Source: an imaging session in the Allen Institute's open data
# Inhibition in the visual cortex of a mouse that stopped playing

This mouse had a simple job: lick when the picture changes. It did so fitfully for about seven minutes and then all but gave up, while the pictures kept flashing for the rest of the hour. The session therefore shows something a well-behaved animal would have hidden, namely how the inhibitory cells of primary visual cortex behave as their owner withdraws from a task.

They did not fade along with the behaviour. While the mouse sat still, three quarters of them rebounded after a picture, when the screen was already empty. They marked picture changes nearly as strongly at the end of the hour as at the start, long after the licks had stopped. Their response to a missing picture, often read as a sign of expectation, was absent on average in the opening minutes and built up over half an hour. The cells that gave this response also stayed active for minutes in front of a blank screen.

## The cells and the experiment

Cortical inhibition comes from a few families of neurons. Parvalbumin (PV) cells inhibit the cell bodies of excitatory neurons, and somatostatin (SST) cells inhibit their dendrites. VIP cells mainly inhibit other inhibitory cells, and neurogliaform cells spread slow inhibition, especially in layer 1. In this four-month-old female, the fast calcium indicator jGCaMP8s was targeted to all of them together. The recording does not say which cell belongs to which family, so every family assignment below is a guess.

The microscope followed 560 cell bodies, not counting likely duplicates, in a column 400 µm wide. Eight planes, from 44 to 314 µm deep, spanned layer 1 to about the bottom of layer 2/3, and each was imaged about 11 times a second. Activity is given as ΔF/F, the percentage rise in fluorescence over a cell's baseline.

One of eight natural pictures appeared for 0.25 s every 0.75 s, with grey in between. It repeated several times and then changed, and 208 flashes were left out. By the usual protocol these pictures were the mouse's second set, introduced after training and no longer brand new. Five minutes of blank grey screen came before and after the task, and a short film was shown ten times at the end.

The mouse caught 9 of 29 changes in the first seven minutes and 4 of the remaining 309. A drop of water was logged for each catch and for five free trials, but 16 of these 18 rewards drew three licks or fewer. Perhaps the mouse was not thirsty, or the water was not reaching it. It was still for about 60% of the task and ran for 11%.

## A still cortex answers each picture twice

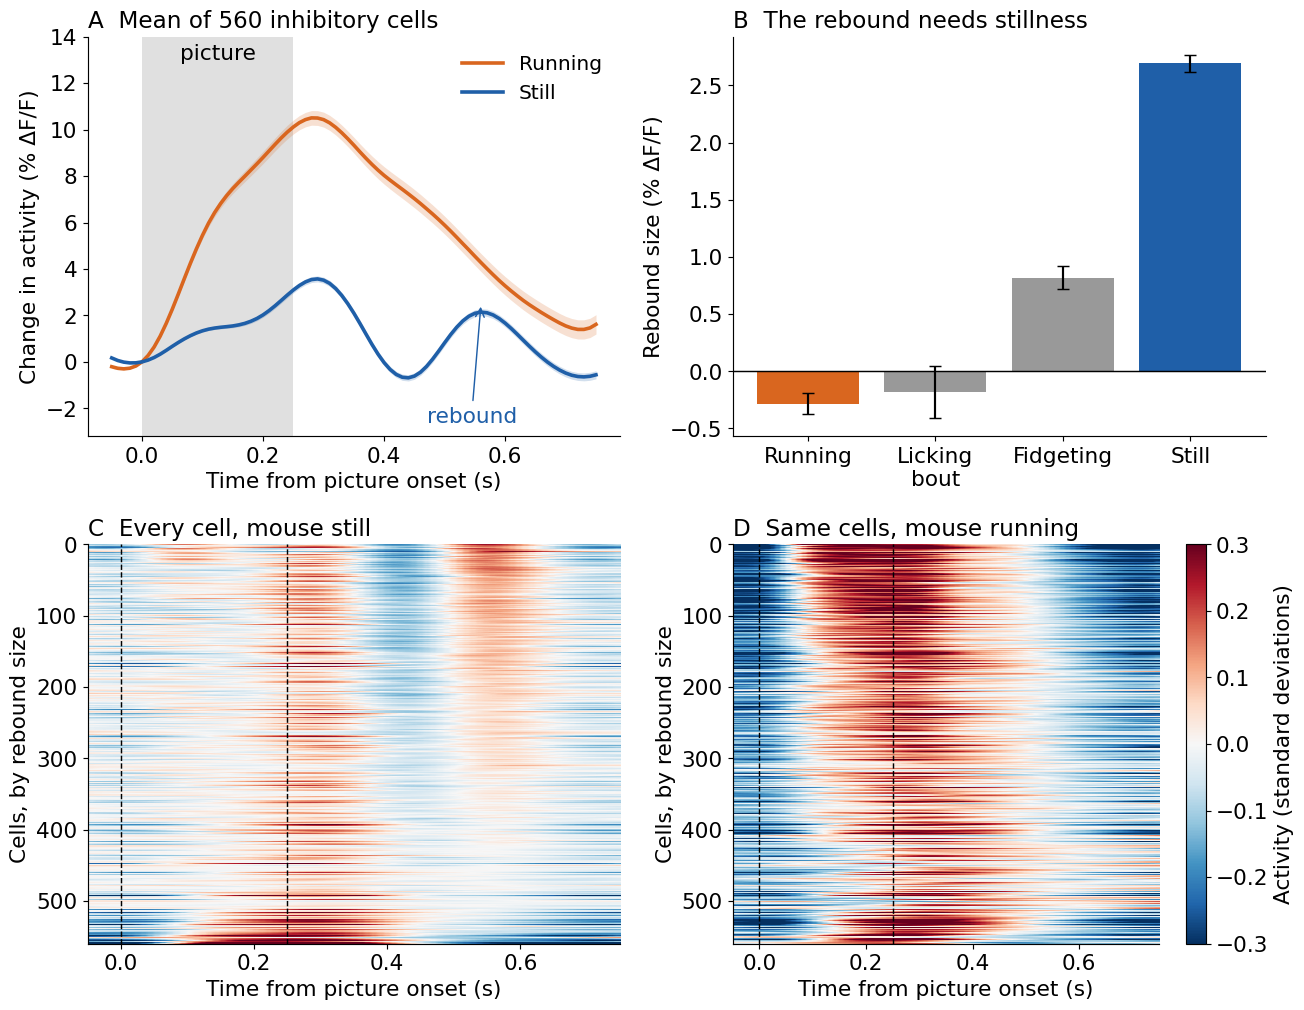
When the mouse was still, the inhibitory population was already rising about 55 ms after a picture appeared and peaked at 0.29 s, just after it vanished. Activity then dropped to a trough at 0.44 s and climbed to a second peak at 0.56 s (panel A). By then the screen had been grey for 0.3 s.

This rebound stood 2.7% ΔF/F above the troughs on either side. It was significant in 416 cells (74%, panel C), including at least half the cells at every depth, although only about half of the rebounding cells were excited by the picture itself. It was a collective event: from flash to flash, its size at 88 µm tracked its size at 232 µm with a correlation of 0.71. It also depended on what had been shown, ranging from 1.1 to 3.9% ΔF/F across the eight pictures. The glow of surrounding axons and dendrites carried it too, but 332 cells kept their rebound with that glow subtracted in full.

Running abolished it. Only 2 cells rebounded during running, against about 334 over the same number of still flashes. Fidgeting cut it to under a third. It also vanished during one minute-long bout of licking late in the session, when the mouse was jiggling the wheel but not running (panel B). The rebound therefore seems to belong to a quiet state of the brain, which even small movements interrupt.

Its timing changed over the hour. The second peak moved from 0.580 s in the first twenty minutes to 0.545 s in the last twenty, and it came earlier for all eight pictures. It also shrank by about a third. The first peak moved by only about 5 ms, so a drifting clock cannot explain the shift.

The two peaks are spaced like a rhythm of nearly 4 Hz. Electrical recordings have shown that familiar stimuli set off oscillations near 5 Hz in mouse visual cortex, more strongly in immobile animals (Journal of Neuroscience, 2021, 41:2656). Two things differ here. Those oscillations are reported to persist during movement. And this one did not keep ringing: when the next picture was omitted, no further beat appeared in the average.

One possible mechanism is a single cycle of pause and recovery in the loop between thalamus and cortex. Thalamic cells in a quiet animal tend to fire a burst after being inhibited, and such a burst would reach the whole column together. That is a guess. A delayed response to the picture's disappearance would look the same, because picture duration never varied.

## Running turns two small responses into one large one

Running raised the activity of 82% of the cells and lowered it in 5%. Mean activity went from 12 to 47% ΔF/F. On top of that, the response to a repeated picture grew from 2.0 to 9.2% ΔF/F, and the number of cells excited by it rose from 287 to 480 (panel D above). The contrast is somewhat exaggerated, since in stillness each response starts on the tail of the previous rebound.

The small response of the still cortex was nonetheless highly informative. Given equal numbers of examples from comparable runs of repeats, the population's activity identified which picture was on the screen in 95% of still flashes and 99% of running ones, where chance is 12.5%. Running helped small groups more: 50 cells managed 60% in stillness and 78% in running.

Running is known to recruit VIP, SST and PV cells alike during visual stimulation (Pakan and colleagues, eLife, 2016), and the broad recruitment in this column fits that. Arousal probably strengthens the excitatory drive to all of them while taking the thalamus out of its bursting mode. That would explain both the gain and the loss of the rebound.

## The licks stop, then the twitches, but the cortex carries on

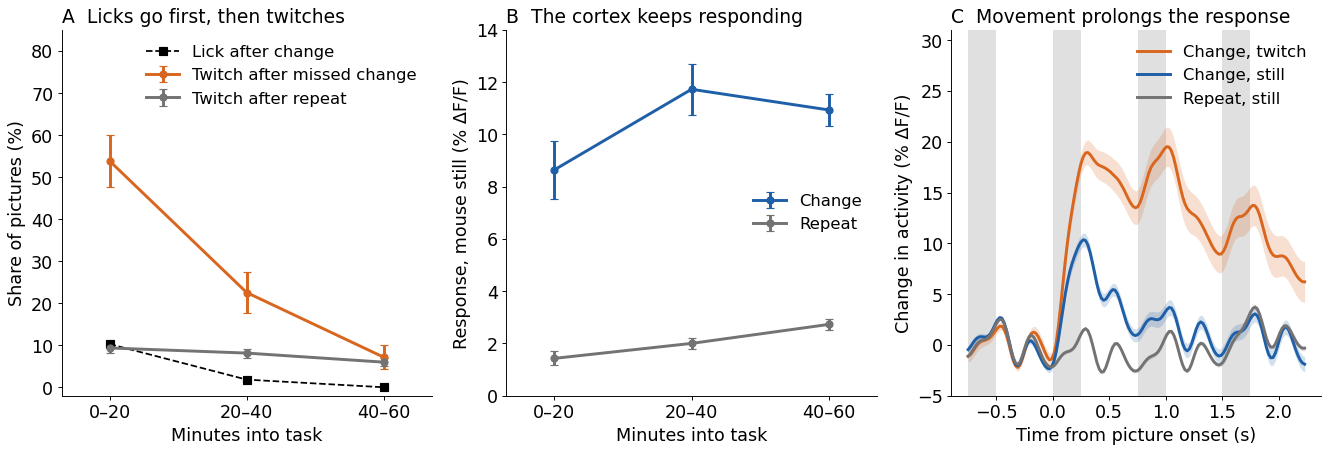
A missed change was not necessarily an unseen one. In the first twenty minutes, the resting mouse twitched the wheel after 54% of the changes it did not lick for (35 of 65), against 9% of repeated pictures. A twitch here means any wheel movement above 1 cm/s before the next flash, and some may have accompanied licks that the sensor missed. The typical one began 0.40 s after the change, a little sooner than the 0.55 s of a rewarded lick, and moved the wheel about a centimetre. Omitted pictures provoked nothing of the kind.

This covert reaction faded in its turn, to 23% of changes in the middle twenty minutes and 7% in the last, by then no different from the 6% after repeats (panel A).

The inhibitory cells showed no such collapse. With neither a lick nor a twitch, 492 cells (88%) responded more to a changed picture than to a repeated one, and only 4 responded less. The mean response was five times larger, 10.8 against 2.1% ΔF/F. Across the three thirds of the hour it measured 8.6, 11.7 and 10.9% ΔF/F (panel B). Counting all changes, with or without movement, it slipped by a fifth, from 14.3 to 11.5% ΔF/F. Even in the last third, the population ranked a single change above a single repeat 98% of the time.

The extra response lasted for one flash, and was gone by the new picture's first repeat. Fast adaptation, specific to each picture, in the excitatory cells and synapses that feed the interneurons would be enough to produce it. No dedicated change detector is needed.

Movement came with a larger and longer response (panel C). When the mouse twitched, the first peak was nearly twice as high, and part of that excess came before the wheel moved. About a second after a change, activity was still raised by 14% ΔF/F if the mouse had twitched, and by 1% if it had not. A twitch after an ordinary repeat gave nearly the same lasting rise, 13%. So the brief response needs only the picture, though it varies with the animal's state, and the long tail belongs mostly to the animal's reaction. A reasonable guess is that whatever failed when this mouse quit lay beyond primary visual cortex, in the circuits that turn a visual event into action.

## The response to a missing picture builds up over half an hour

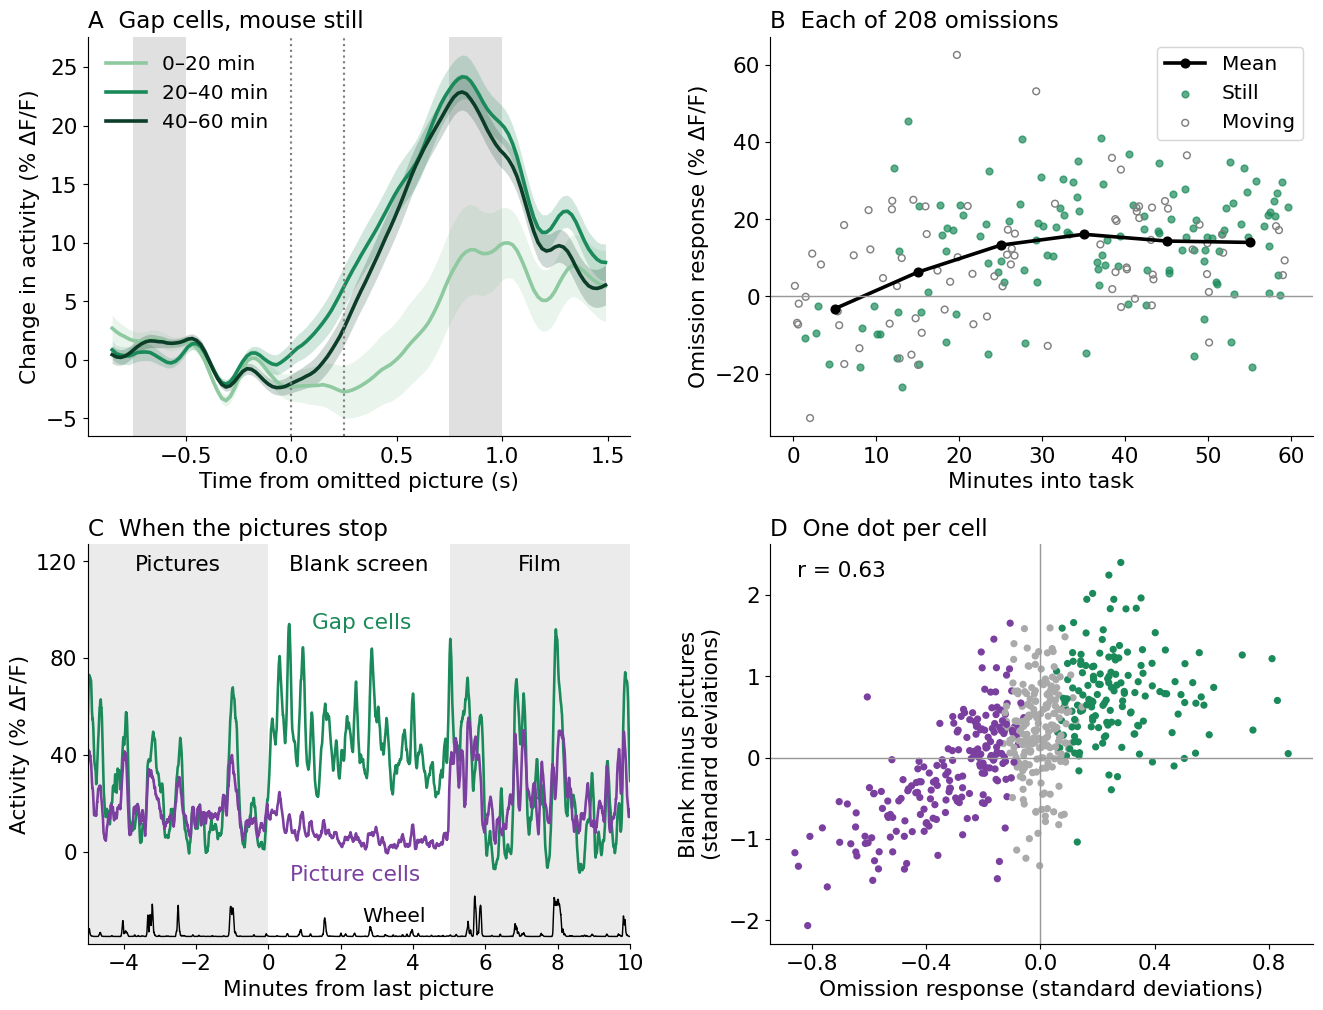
When a picture was omitted, 155 cells (28%) ramped up until the next picture cut them off (panel A, where dotted lines mark the missing flash). Call them gap cells. Another 202 (36%) fell. Nearly all of those were cells that pictures excite, so call them picture cells. The groups are the two ends of a continuum, but a cell's place on it was very repeatable, correlating at 0.97 between alternate omissions.

Such ramps are known from VIP cells, which ramp during omissions of familiar pictures but are driven by the pictures themselves when these are new (Garrett and colleagues, eLife, 2020). Here the ramp developed within one sitting. In successive ten-minute blocks, the gap cells' omission response was −3, 6, 13, 16, 14 and 14% ΔF/F (panel B). Only 28 cells responded significantly in the first twenty minutes, and 153 did in the next twenty, over a similar number of omissions. Early on, the climb began roughly 0.4 s after the picture was due; later it began at about 0.1 s.

The growth was not simply the result of the mouse moving less. Among omissions during stillness, the response still rose from 1 to 16% ΔF/F between the first and second thirds, and over the whole session it was similar in running and at rest. More than half the cells brightened or dimmed by over a quarter during the hour, probably as the focus drifted, but the ramp grew alike in both kinds. Nor was the change confined to gap cells. In stillness the picture cells' dip shrank from 13 to about 5% ΔF/F over the same period, so both groups shifted towards more activity in the gap.

One guess is that each picture leaves a wake of suppression, and that this wake shortens with repeated exposure. That would bring forward both the ramp and the rebound. However, exposure, loss of motivation and slow changes in arousal all advanced together, and one session cannot separate them. What it does show is that a strong omission response needs neither licking nor reward.

## Gap cells prefer a blank screen

If gap cells signalled only a broken expectation, they should settle once the pictures have clearly ended. They did not (panel C above). Counting only moments of stillness, their activity rose from 13% ΔF/F in the last ten minutes of pictures to 44% on the blank screen. It was still 36% in the fifth minute, and it dropped to 15% during the film. Of the 155 gap cells, 147 were more active on the blank screen, as were three quarters of the cells in neither group, while the picture cells' mean activity halved. The inhibitory population as a whole was more active with nothing to look at, at 23 against 14% ΔF/F.

Across all cells, the response to a single missing flash predicted the response to five minutes of blank, with a correlation of 0.63 (panel D), although among gap cells alone a bigger ramp did not mean a bigger rise. Differences in how strongly cells follow running explained none of this. The correlation was 0.50 for the blank screen before the task, when the day's rhythm of flashes had not yet begun. That is weaker evidence, since arbitrary stretches of the task reached 0.40.

The simplest reading is that pictures hold these cells down and an omission lets them go. This fits the finding that VIP cells are suppressed by high contrast, with SST cells tuned the opposite way (Millman and colleagues, eLife, 2020). It also fits spike recordings in this task, in which visual cortical neurons ramp straight through the moment of the missing picture (Science Advances, 2025, 11:eadv5651). Inhibition from picture cells is a plausible source of the suppression, though no connections were measured.

Release may not be the whole story. Only 37% of gap cells dipped measurably with each flash, and 48% rose briefly, so the suppression would have to be slow and sustained. And on the one occasion when the pictures stopped for good, the gap cells took about two seconds to rise, longer than in an average omission.

## Depth separates the roles more than distance does

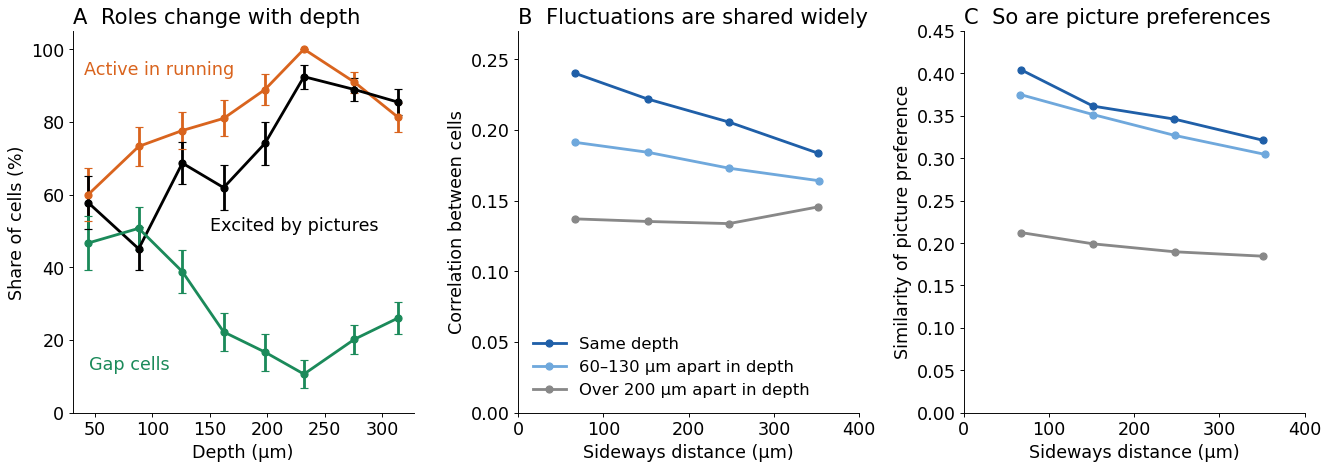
Gap cells made up 48% of the cells in the top 100 µm and 19% of those below 200 µm, with a minimum of about 10% at 232 µm (panel A). Excitation by pictures ran the other way, from 50% of the shallow cells to 88% of the deep ones, or from a third to two thirds with the surrounding glow subtracted in full. Pictures suppressed 38% of shallow cells and only 7% of deep ones, and this suppression largely disappeared during running. Running recruited about 60% of the cells at 44 µm and every cell at 232 µm.

This probably reflects the known layering of the families, with VIP and layer 1 cells near the surface and more PV and SST cells below. The gap cells at 44 µm are notable because layer 1 holds relatively few VIP cells. They hint that the omission ramp extends to other families.

Sideways distance mattered less. In the still mouse, flash-to-flash fluctuations correlated at 0.24 between cells within 100 µm of each other in a plane, and at 0.18 beyond 300 µm. Cells more than 200 µm apart in depth correlated at 0.14, whether or not one lay above the other (panel B). A single shared signal, which followed wheel movement, accounted for 37% of all second-to-second variation during the task.

Picture preference followed much the same pattern. Its similarity, the correlation between two cells' responses to the eight pictures, fell from 0.40 for close neighbours to 0.32 beyond 300 µm, and was about 0.20 for cells far apart in depth (panel C). Most of this was a common liking for the same pictures. With that set aside, close neighbours kept a similarity of 0.13 and distant ones none. This gradient is weak, but it exceeded chance, appeared between separate planes and survived subtraction of the surrounding glow. Interneurons probably share a broad drive, with a small local addition from nearby excitatory cells that view the same patch of the picture.

## Almost no cell stays out

Inhibitory activity here was dense. Of the 560 cells, 550 were locked in some way to the flash cycle, and 523 responded repeatably to the film. Only five responded to nothing shown. Their signals barely exceeded the noise, and two of them still followed running, so there is no evidence of a silent inhibitory class. Cells that never lit up could, however, have gone undetected.

The typical responsive cell answered five of the eight pictures with more than half its best response. On a sparseness scale where 0 means equal responses to all pictures and 1 means a response to only one, the median was 0.16 for newly changed pictures and 0.26 for repeated ones. Shallow cells were choosier about changed pictures than deep ones, at 0.19 to 0.28 in the top five planes against 0.11 to 0.14 in the bottom three. Their activity was also more dominated by occasional large events, with a skewness of 1.2 against 0.4 in the deepest plane, although noisier signals at depth contribute to that difference.

Single cells were poor witnesses. In the median cell, the pictures explained under 4% of the fluctuation within a flash cycle. Yet together, over the whole session, the cells identified the picture on more than 99% of single repeated flashes. The pattern was almost as legible at the end of the grey interval, though the indicator's slow decay contributes to that. This is what one expects of neurons that each pool many excitatory inputs with a slight bias. Their combined output went on reporting what was on the screen, and when it changed, for as long as the pictures ran.

